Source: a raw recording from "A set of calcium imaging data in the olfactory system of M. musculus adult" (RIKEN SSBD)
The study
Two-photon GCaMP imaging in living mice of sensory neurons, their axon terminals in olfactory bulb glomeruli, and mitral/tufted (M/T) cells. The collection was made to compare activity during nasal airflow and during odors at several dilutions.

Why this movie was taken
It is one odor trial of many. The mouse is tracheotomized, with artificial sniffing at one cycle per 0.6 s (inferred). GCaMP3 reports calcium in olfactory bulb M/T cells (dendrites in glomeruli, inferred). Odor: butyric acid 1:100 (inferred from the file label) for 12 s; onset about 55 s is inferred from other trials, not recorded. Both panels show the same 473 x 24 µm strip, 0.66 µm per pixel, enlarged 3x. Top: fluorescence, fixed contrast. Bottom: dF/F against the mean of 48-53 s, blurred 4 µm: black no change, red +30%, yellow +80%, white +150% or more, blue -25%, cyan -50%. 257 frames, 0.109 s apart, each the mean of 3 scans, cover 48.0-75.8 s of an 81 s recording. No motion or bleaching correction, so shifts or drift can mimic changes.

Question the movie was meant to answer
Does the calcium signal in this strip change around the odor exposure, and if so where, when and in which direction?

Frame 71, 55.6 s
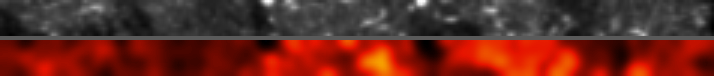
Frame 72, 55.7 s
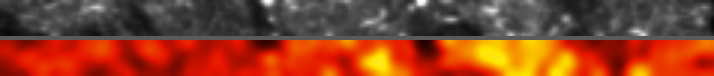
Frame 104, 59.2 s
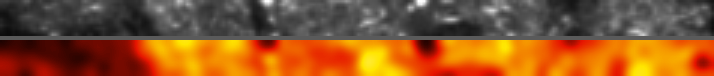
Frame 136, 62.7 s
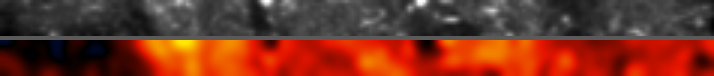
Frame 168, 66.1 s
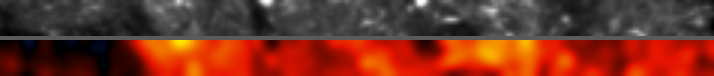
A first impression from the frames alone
The patch that outlasts the odor was also slow to build, which fits poorly with simple high receptor sensitivity. Seen: at 55.6-55.9 s this patch was among the less raised tissue, at 55.7 s about 20-40% against 55-80% in the patch beyond the central one. It peaked last (about 57.5 s against 56.4 s), then held best during odor and stayed raised for seconds after the presumed offset. The notes explain the persistence by sensitive receptors detecting residual odor. Established knowledge: higher effective odor drive usually shortens glomerular latency, so a very sensitive glomerulus would be expected early. Inference: slow on and slow off together suggest slow odor access and clearance at those sensory neurons (a soluble acid retained in mucus, or a poorly ventilated nasal region), slow receptor unbinding, early feedforward inhibition, or recurrent excitation within the glomerulus. One pair of patches cannot decide.

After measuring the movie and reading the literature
Slow to build and slow to fade glomerulus
In four of four recordings of one strip of mouse olfactory bulb, one patch took about three quarters of a second to build most of its response to butyric acid, longer than four of five other patches, and was the only one clearly still raised two seconds after the odor is thought to have stopped.

What would decide the cause could not be run here: axon-terminal imaging of this patch, a dilution series, changed flow, or another odor. What can be counted is four recordings of one field, one odor and one dose.

A sniffed odor usually drives a glomerulus to near full strength within a sniff or two and lets go soon after the odor stops. One patch beside the weak end does neither. In the main movie it stood at 0.25 dF/F when the patch beyond the centre stood at 0.59 (frame 72), and its first sniff reached 45% of its peak against 81%. It needed 0.71-0.77 s to reach 80% of peak, longer than four of the five other regions in four of four trials; the right patch was as slow. About two seconds after the presumed offset it was still at +0.19 to +0.31 in four of four trials, while the others lay between -0.11 and +0.07.

Three details of the first account need care. All regions begin within about a frame of each other, yet this patch has the latest extrapolated onset in four of four trials, by tens of milliseconds or less. Any fast signal shared across the strip would hide a larger lag. It is last to peak in three of four trials. It holds best during odor in only two of four.

A simple high-affinity account expects an early half-maximum, and it came late in four of four against the patch beyond the centre. So that objection stands for the simple version. It does not refute sensitivity: a saturating sensor reading a decaying residue would decay far more slowly than it rises, as seen, and a fuller first sniff tended to go with more persistence (r = 0.87, p = 0.13, n = 4).

Nor need slow-on and slow-off share one cause. A single linear filter fails (0.2-0.5 s at onset, 4 s at offset), and the right patch builds slowly but shuts off promptly. Across columns, three of four trials favour a link and one does not.

I favour a glomerulus-specific slow sensory drive inherited by the tufts (about 50%, inferred). The nearest paper opened, PMC8059884, reports slow facilitating rises and slow returns after offset that differ among glomeruli for one odor and match mitral/tufted calcium. Blocking multisynaptic excitation increased facilitation (PMC8578712), which counts against recurrence. PMC6597857, which finds output diversity beyond sensory input, counts against a purely sensory cause.

Averaging, blur and drift could shift lags of tens of milliseconds but not create second-long differences repeated in both panels and four trials. The result is a repeatable case of known diversity. The probable source (Iwata et al. 2017) could not be read and may plot these traces.

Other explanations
1. HIGH-AFFINITY RECEPTOR WITH RESIDUAL ODOR, plus early inhibition or slow recruitment (25%, inferred). For: offset much slower than onset is what a saturating readout of a decaying residue gives; fuller first sniff with more persistence (n=4, not significant). Against: P reaches half of peak at 0.18-0.54 s against 0.06-0.12 s in 'beyond' (4 of 4), and its onset is latest in 4 of 4. The simple version therefore fits poorly, as the first reader said; it is not refuted, because neither affinity nor dose was tested.

2. RECURRENT OR EXTERNAL TUFTED EXCITATION WITHIN THE GLOMERULUS (15%). For: fast/slow asymmetry and irregular pulses in the tail. Against, from print: blocking multisynaptic excitation overall increased facilitation (PMC8578712), measured on glutamate. Not tested here.

3. SLOW CALCIUM OR INDICATOR KINETICS IN P AS SOLE CAUSE (5%). Against: P follows 1.66 Hz sniffs during odor (0.11-0.15) and rises to 80% in under 0.8 s. A contribution to the tail is not excluded.

4. MOTION, FOCUS, BLEACHING, DISPLAY, AVERAGING OR EXCERPTING (5%). Against: both panels agree, 4 of 4 trials agree, and P stays up while the weak end goes below baseline. These can distort lags of tens of ms.

5. MIXING WITH A FAST COMMON NEUROPIL/OUT-OF-FOCUS SIGNAL (can coexist with all). In trial 14 P's first-sniff maximum (0.39) is close to the weak end's (0.35). This would hide, not create, a late onset. Not separable in this strip.

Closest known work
- Nearest: PMC8059884 (opened at passages). Glutamate onto mitral/tufted dendrites shows prolonged increases that return slowly after offset, and slow 'facilitating' rises (example hexanoic acid), differing among glomeruli for one odor and highly correlated with mitral/tufted calcium; much of the diversity is attributed to sensory input. Higher dose recruits slow rises in weakly responding glomeruli and more adaptation in sensitive ones. Same: glomerulus-specific slow build-up, slow offset, artificial inhalation. Differs: shorter odor. Left as new: one patch showing both features for butyric acid over 12 s. I did not see a test there of whether one predicts the other, but I read passages, not the whole paper.
- PMC6397951 (opened at passages): some glomeruli prolonged beyond offset, others slow-rising with late peaks, depending on the glomerulus-odor pair. Differs: juxtaglomerular cells, aldehydes, 2 s.
- PMC8578712 (opened at passages): blocking multisynaptic excitation overall increased facilitation across inhalations. Differs: glutamate imaging with drugs.
- PMC6597857 (opened at passages): mitral/tufted latency and duration diversity not fully explained by sensory input; this counts against a purely sensory account.
- PMC6768483 (opened at passages): rise time varies by bulb region, strong responses need not be fast; discusses airflow and sorption.
- Iwata et al. 2017: not available, not opened.

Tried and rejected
- 'Onset is not delayed' was my first reading from whole frames and normalized crossings. Sub-frame extrapolation did not support it: P is latest in 4 of 4. Withdrawn.
- One low-pass filter linking P to 'beyond' at onset and offset: rejected; 0.2-0.5 s against 4 s.
- Slow-on predicting slow-off across columns: rank correlation of first-sniff fraction with persistence is -0.05/-0.83/-0.69/-0.74 for trials 11/13/14/15; excluding P, +0.22/-0.77/-0.46/-0.50. Three of four favour the link, one does not. Columns are not independent (about six patches), so p values are unusable; unresolved.
- The same across trials: opposite sign, n=4, not significant. First-sniff fraction also shifts in other regions, so odor arrival phase may drive it.
- P slower than every other patch: rejected; right is as slow.
- Sniff-locked persistence after offset: not shown.
- Removing a shared signal from P: direction clear (later onset, smaller first sniff, 4 of 4), size arbitrary, and full subtraction is noisy.
- Bottom-panel decoding uses an approximate colour scale (mean residual about 3 of 255). Grey-panel dF/F is about twice as large, presumably from black-level subtraction, so only its timing and ratios are used.

